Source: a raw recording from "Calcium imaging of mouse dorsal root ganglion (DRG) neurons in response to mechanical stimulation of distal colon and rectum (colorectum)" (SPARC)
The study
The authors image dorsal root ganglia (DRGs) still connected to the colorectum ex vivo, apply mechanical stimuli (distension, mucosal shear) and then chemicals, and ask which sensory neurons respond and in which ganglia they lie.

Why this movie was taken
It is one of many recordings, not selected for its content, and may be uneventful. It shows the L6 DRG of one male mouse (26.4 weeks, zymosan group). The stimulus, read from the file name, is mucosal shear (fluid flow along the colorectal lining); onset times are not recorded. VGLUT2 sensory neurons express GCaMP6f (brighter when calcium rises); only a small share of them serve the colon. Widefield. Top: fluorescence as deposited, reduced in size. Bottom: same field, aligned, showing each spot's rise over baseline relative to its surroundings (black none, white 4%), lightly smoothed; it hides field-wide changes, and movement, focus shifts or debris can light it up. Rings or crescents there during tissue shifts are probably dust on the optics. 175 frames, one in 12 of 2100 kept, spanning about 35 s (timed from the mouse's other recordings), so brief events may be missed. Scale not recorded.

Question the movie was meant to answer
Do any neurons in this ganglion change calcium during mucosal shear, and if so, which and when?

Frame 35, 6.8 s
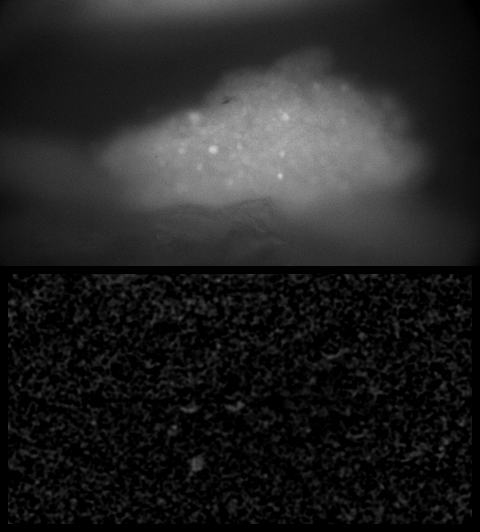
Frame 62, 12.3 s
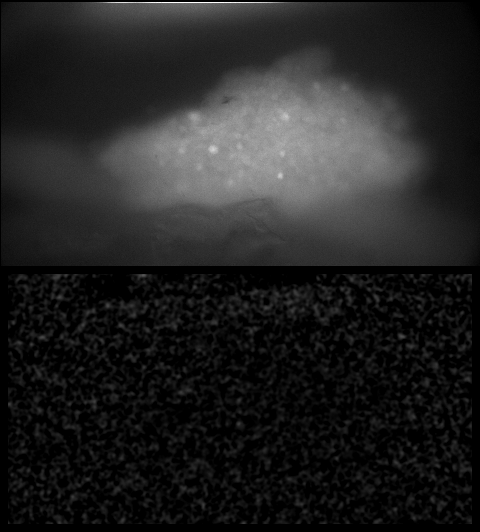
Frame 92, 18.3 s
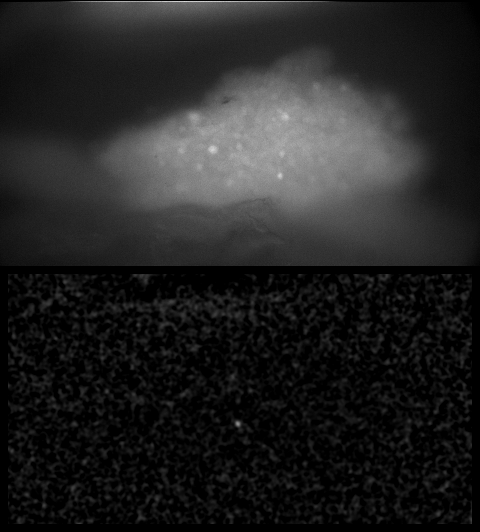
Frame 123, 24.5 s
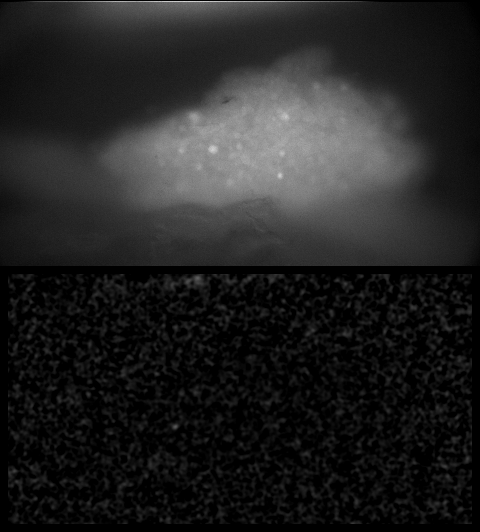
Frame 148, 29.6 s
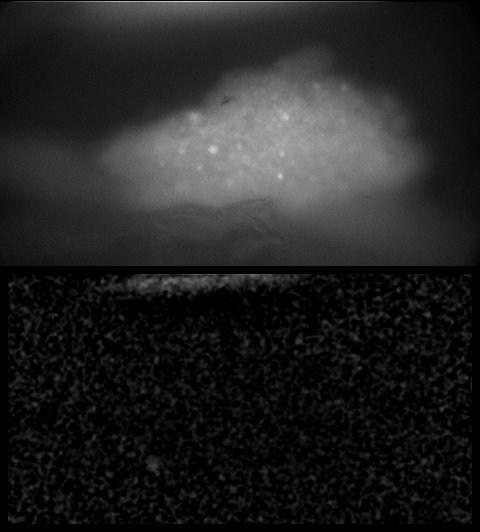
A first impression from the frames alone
Switch-like, partly rhythmic tissue movement from about 10 to 28 s, which may time-stamp the fluid flow. Seen: the notes call the movement jitter, but the kymograph shows separate bright stripes near 11.4, 12.0, 12.8, 14.3, 15.8, 17.4, 20.2, 21.0, 22.0, 23.8, 24.6, 25.6, 26.4 and 27.4 s (read by eye). Many gaps are 0.7-1.0 s and several others 1.5-1.8 s. From about 28 s the band stays bright. The tissue therefore seems to switch between two positions and then lock into one. Inference: a pulsatile pump or flow line tugging on the attached tissue could do this, giving an internal marker of the shear period that the metadata lack. Colonic muscle contraction, table vibration or aliasing of a faster vibration by the 1-in-12 sampling are alternatives.

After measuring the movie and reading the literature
Ganglion sways about once a second during flow
The flickering band at the picture's edge is a by-product of image stabilisation, but it betrays a real, small, rhythmic sway of the whole ganglion, found in 3 of 4 flow recordings and 0 of 2 pressure recordings from one mouse; that the flow causes it is untested.

What cannot be tested comes first: no valve log, no-stimulus recording, full-rate unregistered frames or second mouse was available, so cause and true frequency stay open. Everything comes from one ganglion.

The stripes are there. All 14 peaks match the reader's times within about 0.2 s. But they are a border effect. The deposited panel carries black padding one to three rows deep at its top, with a saturated streak beneath it, as image stabilisation leaves; the source paper describes such registration. All 14 peaks fall on frames with one row of padding, and the band goes dark at two or three. Raw brightness just inside changes by under 1%. The final "lock" is padding held at one row. The upper tissue is not the source.

The padding nevertheless records how far the ganglion was shifted. The ganglion stays within a fraction of a pixel, while rings resembling dust on the optics move. Using a template from another movie and pixels far from the edge, ring position follows the padding at r=0.90 in the main movie, and shows the same 1.12 Hz rhythm (p=0.002 against an autocorrelated null), absent before 9 s and after 32 s. The ganglion therefore truly swayed on the camera. Going against this, the small residual vertical movement in this movie has no rhythm.

The rhythm appears in 3 of 4 shear movies. L1_4s shows it in padding, rings and residual at 1.28 Hz; L2_3s only in uncorrected residual movement at 1.38 Hz, with padding not significant and rings not following it (r=0.26). L1_1s fails: it sits on a still plateau for about 4 s and shows steps by eye only late. It appears in 0 of 2 distension movies, where the same traces catch large steps near 13, 19 and 26 s. Some non-rhythmic residual movement persists after 32 s in two shear movies. Six movies are too few to prove specificity.

By inference, flow-driven movement is the best explanation, about 70%. The passages read name hydrostatic columns and valves, no pump, and the rate drifts, so oscillation of colon, tubing or outlet fits somewhat better than a fixed-speed pump. Contraction is not excluded: the 2019 bath held nifedipine, the 2021 recipe lists none. With one frame in 12 kept, about 1 Hz may be an alias.

The paper already reports over 30 um of movement in shear or distension and describes a plot for distension. A uterus study already treats stabilisation shifts as kinematics. What remains is a modest point: shear here may be pulsatile, inside the 0.3-5 Hz band used for shear responses, and the shift is an imperfect flow marker, as L1_1s shows.

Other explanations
1. Pulsing pump (about 0.2, part of the 0.7): the methods passages read name hydrostatic columns and valves, no pump; drift argues against a fixed speed.
2. Flow-driven oscillation of colon, tubing, outlet or valve (about 0.5, part of the 0.7): fits drift and absence in static distension; no direct evidence.
3. Colon muscle contraction evoked by flow (about 0.12): the 2019 bath contained nifedipine but the 2021 recipe lists none, so contraction is not pharmacologically excluded; about 1 Hz is fast for colon (general knowledge).
4. Vibration or motion unrelated to flow, true rate hidden by aliasing (about 0.13): three shear movies could coincide by chance. A constant vibration is disfavoured by its absence in 0 of 2 distension movies and before about 9 s.
5. Registration jitter only (about 0.05): the ganglion stays in place while rings move with the padding (r=0.90, 0.93, 0.93 in three shear movies). L2_3s has r=0.26; there the rhythm is uncorrected ganglion movement instead.
6. Upper tissue moving or brightening by itself as the source of the stripes: rejected.

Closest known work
PMC7991386 (opened, passages plus one long section): nearest. Same preparation; reports DRG displacement during shear and distension, corrects it, plots it for distension. Left as new: an approximately 1 Hz pattern in 3 of 4 shear movies, readable from padding in deposited files.
PMC4280886 (opened, passages): uterus calcium imaging; states that stabilisation yields tissue kinematics as a by-product. So using the removed motion as a signal is known; here the tissue and stimulus differ.
PMC6513768 (opened, passages): same group and stimuli; valves used to limit motion; no rhythm found in passages read.
PMC11759666 (not opened): external motion sensors.

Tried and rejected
Stripes as tissue brightening or sliding: rejected. Two positions then a lock: rejected; at least three padding depths, ending at a constant 1 row. Rhythm in main-movie vertical residual: none (p=0.58-0.76); horizontal marginal (p=0.06; 0.024 and 0.016). L1_1s: negative throughout by spectrum. L2_3s edge alone: not significant (p=0.11). Many windows and traces were tested without multiple-test correction; the key values are at the floor of the null (1/501). First script failed on an argument, redone.

Could processing have produced it? The stripes, yes: registration padding plus the rise-map baseline. The sway, unlikely, because rings well away from the edge and uncorrected residuals show it. Its apparent rate, yes: keeping 1 frame in 12 can alias a faster motion. Edge position is quantised and blind to small or upward shifts, so onset and end times are approximate.

